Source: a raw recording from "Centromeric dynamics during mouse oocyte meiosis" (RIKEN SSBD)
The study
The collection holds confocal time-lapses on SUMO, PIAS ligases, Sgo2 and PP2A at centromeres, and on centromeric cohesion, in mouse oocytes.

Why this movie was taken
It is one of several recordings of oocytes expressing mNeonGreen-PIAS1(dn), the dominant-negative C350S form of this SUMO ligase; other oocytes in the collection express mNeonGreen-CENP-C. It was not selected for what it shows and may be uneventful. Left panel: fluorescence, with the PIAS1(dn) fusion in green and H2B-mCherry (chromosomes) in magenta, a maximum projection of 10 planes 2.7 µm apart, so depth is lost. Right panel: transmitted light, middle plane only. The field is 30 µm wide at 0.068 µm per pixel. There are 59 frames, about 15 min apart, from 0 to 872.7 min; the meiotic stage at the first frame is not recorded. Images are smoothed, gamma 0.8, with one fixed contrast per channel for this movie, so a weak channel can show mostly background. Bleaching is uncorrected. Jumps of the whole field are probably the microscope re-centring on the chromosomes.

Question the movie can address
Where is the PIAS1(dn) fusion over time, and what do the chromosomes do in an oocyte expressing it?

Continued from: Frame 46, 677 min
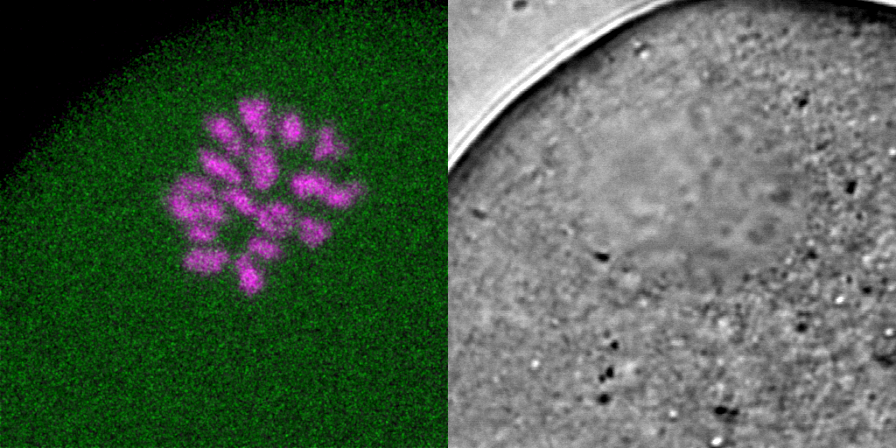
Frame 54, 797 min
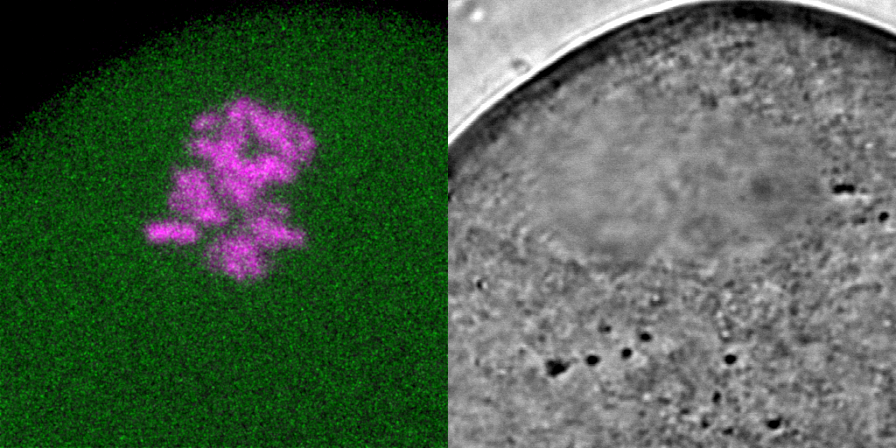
The oocyte is still rearranging its retained chromosomes in meiosis II, probably while a spindle forms around them. Up to 782 min they kept changing neighbours in a group about 13-14 µm wide, with no net gathering. Only the last 15 min brought a modest tightening to about 11 by 12 µm, which may not last. This makes my earlier suggestion of a finished plate seen end-on less likely.

The clear zone became a faintly streaked oval about 20 µm long, roughly parallel to the cortex, with chromosomes across its middle. From 752 min several elongated chromosomes pointed in similar directions, and one flanking body now lies along the oval's length. A bipolar spindle pulling on sister kinetochores could do this, but tilt and overlap may contribute, and alignment remains incomplete.

No sister sets have parted and no excess of small bodies has appeared, so there is no sign of widespread loss of centromeric cohesion, though single chromatids could hide in the overlaps. PIAS1(dn) remains diffuse, without chromosomal foci.

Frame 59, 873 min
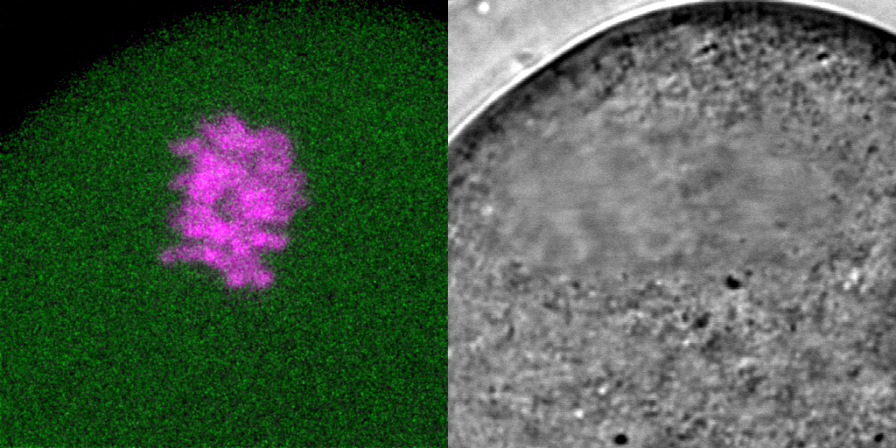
The oocyte is finishing meiosis II congression: its bipolar spindle has gathered the chromosomes into a rough band that approaches a metaphase II plate. Progress was uneven. The chromosome flanking the group rejoined it by 843 min, having looked like two joined bodies at 828 min, perhaps a dyad under tension. Others jutted toward the opposite pole at 828-843 min and were drawn in by 858 min. The group narrowed along the spindle axis from about 11-12 to 9-10 µm, while staying about 12 µm across it.

Many chromosomes now lie parallel to the faintly streaked clear zone, as expected if sister kinetochores are pulled toward opposite poles while centromeric cohesin resists. This supports the earlier spindle reading, although the band remains ragged.

No sister sets have parted, so the oocyte may be nearing the usual metaphase II arrest, but the recording ends too soon to show it. Dyads cannot be counted. PIAS1(dn) remains diffuse without foci; its expression has not prevented meiosis I or near-alignment, though subtler effects need controls.

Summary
The oocyte resumes meiosis, separates its homologues once, and rebuilds a spindle around the retained set. PIAS1(dn) was concentrated in the germinal vesicle, whose nucleolus had a chromatin rim, until the envelope broke down between 15 and 30 min; it then spread into the cytoplasm. By 60-90 min H2B marked compact, separate bivalents. They scattered over 25 µm or more, then gathered along one axis by about 181-226 min, probably as unlabelled microtubules formed a bipolar spindle. They tightened into a band at 286 min, loosened by 316 min, stayed loose until about 450 min, and realigned just before anaphase.

The homologues parted by 512 min, about eight hours after breakdown. This implies cleavage of arm cohesin by separase. The two sets carried similar H2B. They were at least 20 µm apart at 542 min, and a polar body was evident from 602 min. The retained chromosomes stayed condensed, without an interphase nucleus. They spread, regrouped, and by 843-873 min neared a metaphase II plate; no sister sets separated.

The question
The movie answers this partly. Localisation is clear at low resolution: PIAS1(dn) fills the nucleoplasm but is weaker over the nucleolus at 0-15 min, then is diffuse from 30 min onward. After breakdown it is no brighter on the chromosomes than beside them and forms no foci, although a small bound fraction could be hidden by soluble protein or noise.

Chromosome behaviour is also clear in outline: condensation (60-90 min), loose alignment (286-450 min), anaphase I (by 512 min), polar body formation (602-632 min) and near-alignment in meiosis II (873 min). Equal segregation and intact centromeric cohesion were not shown, because dyads and chromatids could not be counted. One oocyte cannot show what the mutant changed, or whether its dose suppressed endogenous SUMO ligases.

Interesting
1. Bivalents aligned by 286 min, then lay in a looser group for over two hours before realigning. Repeated correction of kinetochore attachments could cause this, possibly aggravated by impaired SUMOylation; in budding yeast mitosis, SUMOylation dampens error correction (PMC8094117). The clear zone shrank while the group was loose and lengthened as it tightened, so spindle tilt or shortening explains part of it. Two other PIAS1(dn) oocytes in the collection parted homologues at about 441 and 497 min, and one CENP-C oocyte at about 376 min, all having lost the nucleus within about 30 min of the start. That hints at a delay but is far too few. I am unsure of the cause. Tracking kinetochores and microtubules in 3D, with wild-type PIAS1 and uninjected controls, would test it.

2. The diffuse PIAS1(dn) signal rises steadily from 30-45 min, nearly tripling on the display scale by 512 min, before the oocyte's edge comes close; it rises further in meiosis II, when imaging is probably shallower. Two other PIAS1(dn) oocytes brighten too, while the channel away from chromatin does not rise in a CENP-C oocyte, which argues against autofluorescence alone, although display contrasts differ. Continued translation could raise the mutant's dose during meiosis. I am fairly sure of the rise. Fixed-depth imaging, uninjected oocytes and cycloheximide would test its cause.

3. A small, dim body trailed one homologue set at 512 min, and a smaller one lay between the two sets at 632 min. The first holds about as much H2B as a whole homologue and may be a lagging chromosome; the second holds much less and could be a single chromatid or a chromosome partly out of depth. Nothing links the two, and my confidence is low. Faster 3D imaging with CENP-C, followed by metaphase II chromosome spreads, would identify them and reveal aneuploidy.

